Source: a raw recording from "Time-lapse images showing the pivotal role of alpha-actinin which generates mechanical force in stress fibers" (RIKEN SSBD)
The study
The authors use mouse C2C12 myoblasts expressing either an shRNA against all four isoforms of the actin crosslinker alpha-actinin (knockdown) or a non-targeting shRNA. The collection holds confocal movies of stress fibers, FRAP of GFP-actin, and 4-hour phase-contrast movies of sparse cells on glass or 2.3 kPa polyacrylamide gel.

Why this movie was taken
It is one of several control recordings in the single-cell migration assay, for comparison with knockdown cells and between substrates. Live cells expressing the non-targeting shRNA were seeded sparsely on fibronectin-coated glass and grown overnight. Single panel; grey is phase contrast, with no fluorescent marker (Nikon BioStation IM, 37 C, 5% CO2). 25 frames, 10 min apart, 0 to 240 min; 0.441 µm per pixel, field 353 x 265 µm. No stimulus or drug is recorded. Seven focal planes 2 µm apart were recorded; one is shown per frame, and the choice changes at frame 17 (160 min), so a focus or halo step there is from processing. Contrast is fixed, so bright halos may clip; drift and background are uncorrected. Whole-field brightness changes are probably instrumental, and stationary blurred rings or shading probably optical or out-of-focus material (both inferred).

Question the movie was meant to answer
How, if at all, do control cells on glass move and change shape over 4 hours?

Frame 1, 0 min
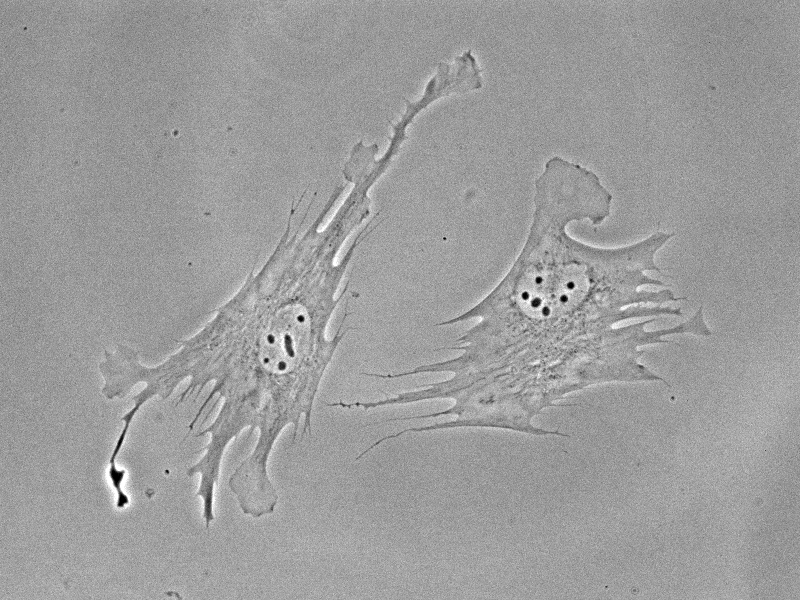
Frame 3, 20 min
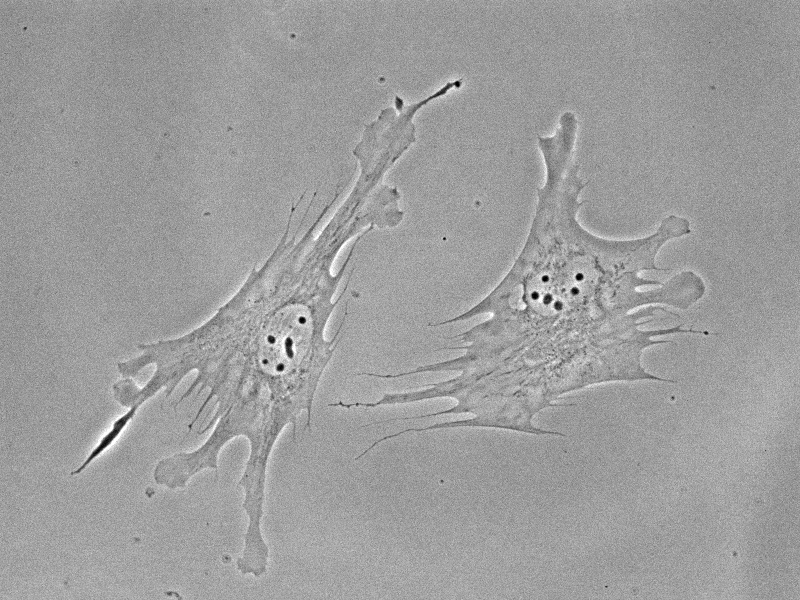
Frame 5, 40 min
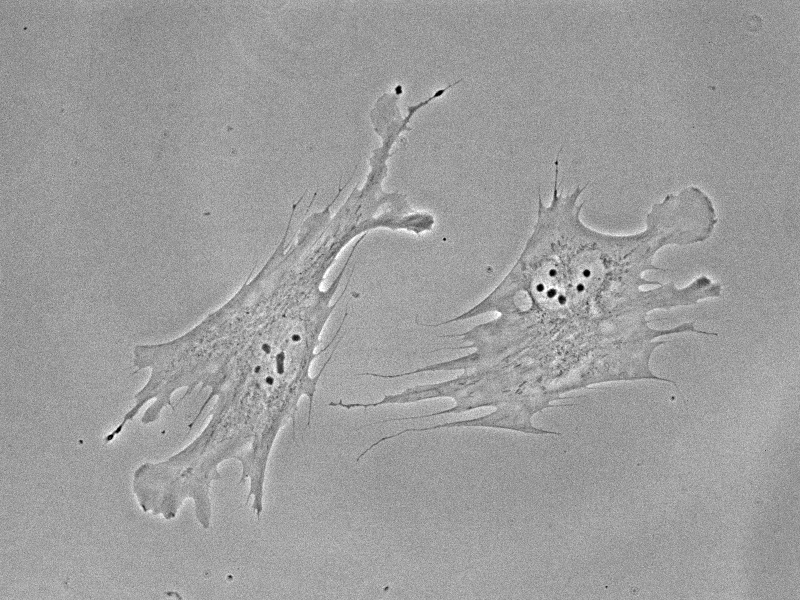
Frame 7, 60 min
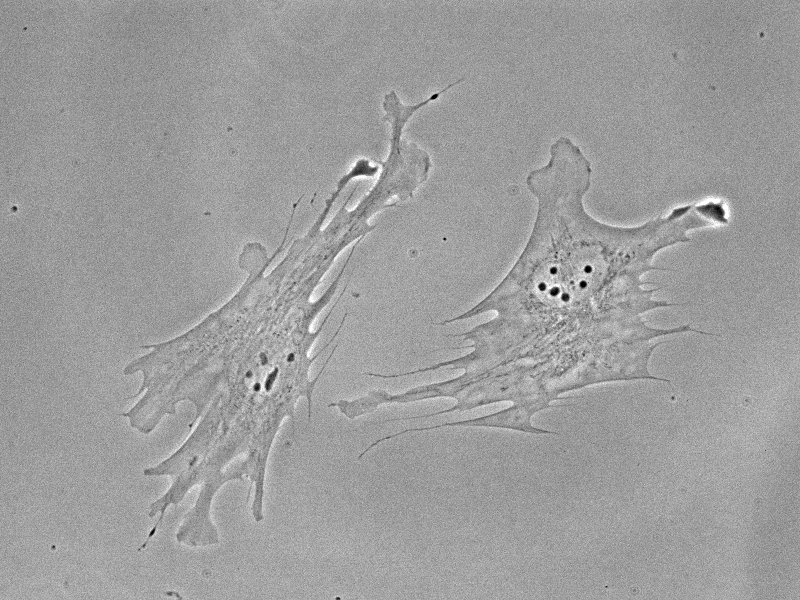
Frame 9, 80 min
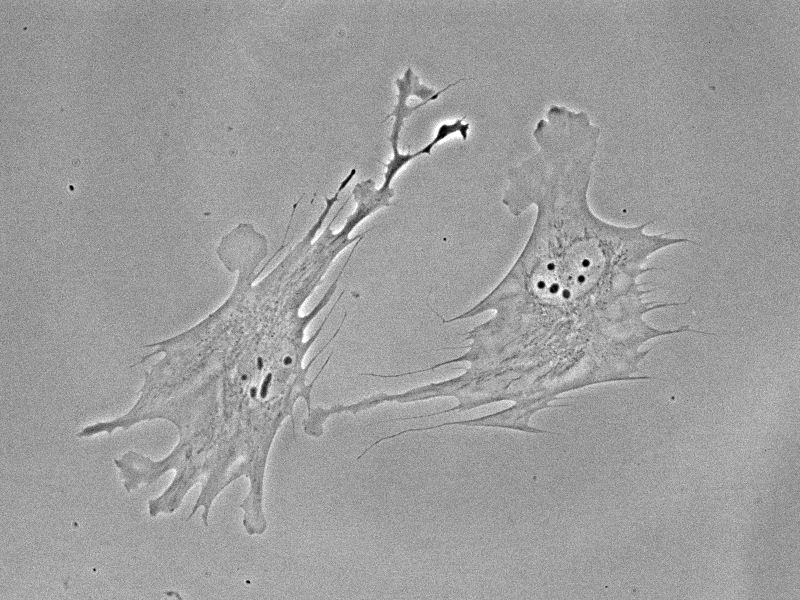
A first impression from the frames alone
Two arms of one cell regrow repeatedly at the same sites and mostly take turns. Seen: the lamella is broad near 0, 70-90 and 160-170 min and has recoiled by 30-40, 110-120 and 190 min. The flank arm is broad near 40-50, 110-130 and 220-240 min and collapses near 60 and 150 min, with a partial recovery and second collapse at 170-190 min. Several peaks of one fall in troughs of the other, but both fail near 190 min. Inference: arms may compete for membrane tension, actin or Rac activity, or each may run its own protrude-thin-recoil cycle of very roughly an hour. The notes describe these events singly, not as alternation. With only two or three cycles, chance is a real alternative.

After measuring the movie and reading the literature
Two arms of one cell trade spread area
In one crawling mouse muscle precursor cell, when one flat arm spread out the arm beside it usually shrank (12 of 13 large changes over four hours), but the arms' lengths did not alternate and only one of three arm pairs in a second cell behaved similarly, so chance is not excluded.

Tests this claim needs and lacks: blind or automatic tracing (two automatic attempts failed), faster sampling, many cells, and perturbation of one arm. Arm length was tested and came out against it (r=-0.13).

The neighbour cell in this control movie has two prominent arms side by side: a lamella beyond the nucleus and an arm on its flank. Frame by frame, each fans out, thins to dark remnants and recoils more than once. I outlined both in every frame. Their area maxima take turns: 10 (lamella), 50 (arm), 90 (lamella), 140 (arm), 160 (lamella) and 240 min (arm, still growing). Area itself is modestly anticorrelated (r=-0.47) and not significant against noise with the same rhythm (p=0.11). Step-to-step changes are more convincing: r=-0.71, p about 0.002 before allowing for the choice of pair, with 12 of 13 large steps opposite. Nucleus movement does not explain this.

Parts of the first account fail. At 150 min the flank arm narrows but stays long; it reaches 52 µm at 190 and recoils by 200. Its last regrowth starts beside the old shaft. After 150 min the relation weakens (r=-0.42). Simulated tracing error lowers the change correlation to a median of -0.51.

In a second control cell, 1 of 3 arm pairs shows significant opposing changes (r=-0.48), one is weak and one absent; its plain area correlation depends on the measuring cut-off. In another control cell two arms lengthen and shorten together by eye. Altogether 2 of 4 measured pairs in 2 cells. Knockdown arms were not measured.

The display shows one focal plane every 10 min with a plane change at 160 min. That could blur timing but not create lobes; the pattern is strongest before the change.

Exchange of spread area in this one pair is what is seen. Whether the arms influence each other is untested: coupling about 45%, chance interleaving of independent cycles about 43%. Tension, Rac or actin competition are inferences only.

The idea is established. The nearest paper, PMC5436877, models melanoma lamellipodia on fibronectin posts growing at each other's expense; competing protrusions are also discussed in PMC7265309 and PMC13279283. What is left as new is only the setting: neighbouring arms of a myoblast on flat glass. The source paper could not be read; its authors' review does not mention arm alternation in the passages read. A decisive test is blind tracing at 1-min intervals over many cells, then optically stopping one arm and asking whether its neighbour grows.

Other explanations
1) Independent protrude-thin-recoil cycles of about 70-100 min whose phases happen to interleave; about 43%. For: similar periods interleave easily over few cycles; area r p 0.11 (AR2); no length relation; pair selected from many arms in two cells; only 1 of 3 pairs in the second cell. Against: change r p about 0.002 before selection; 12 of 13 opposite large steps.
2) Cell-body translation shifting area between fixed measuring windows; about 5%. For: nucleus y correlates with lamella area (-0.54). Against: nuclear-frame and partial correlations are stronger (-0.63, -0.81); lobes of hundreds of µm² visibly come and go.
3) Tracing bias, focus plane or excerpting; about 7%. For: hand outlines; one plane shown per time point; plane change at 160 min; 10-min sampling can miss or alias fast events. Against: lobes and recoils are visible by eye, outlines overlay edges, and the pattern is strongest before the plane change; simulated error reduces but does not abolish it.

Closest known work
PMC5436877 (opened in passages): nearest. Models melanoma cells on fibronectin post arrays with two lamellipodia oscillating out of phase (one protrudes while the other retracts; observations from Park et al. 2017), explained by competition for limited Rac/Rho pools plus slow matrix feedback. Same: fibronectin, antiphase gain and loss of adhered area. What is left as new: only the setting, namely a myoblast on flat glass and two adjacent rather than opposite arms, in one cell.
PMC13279283 (opened in passages): Rac protrusion raises membrane tension and activates Rho distally; discusses tension-based competition of fronts. Coupling idea the same; HL-60 and T cells, optogenetic; no regrowing antiphase arms in passages read.
PMC7265309 (opened in passages): states that multiple protrusions of one cell compete; dendritic cells resolve it by microtubules/Lfc. Not cyclic alternation.
PMC8942371 (opened in passages): local Rac1-GTP limits protrusion and retraction lifetimes in HT1080; compatible with the independent-cycle rival; no arm-to-arm coupling in passages read.
PMC2864235 (opened in passages): Dictyostelium pseudopods with persistent or alternating phases; no arm-pair competition in passages read.

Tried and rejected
Texture thresholding and edge-based automatic segmentation both missed lamellae visible by eye, so neither could test the claim. Circular-shift p values were discarded as too few shifts. Arm length as the readout gave no alternation. A search over lags gave no extra support for area (p 0.26). Viewing movie 'other6' failed through a wrong folder name and was replaced by a check. Left-cell arms in the main movie were viewed but not traced: too many branching arms.

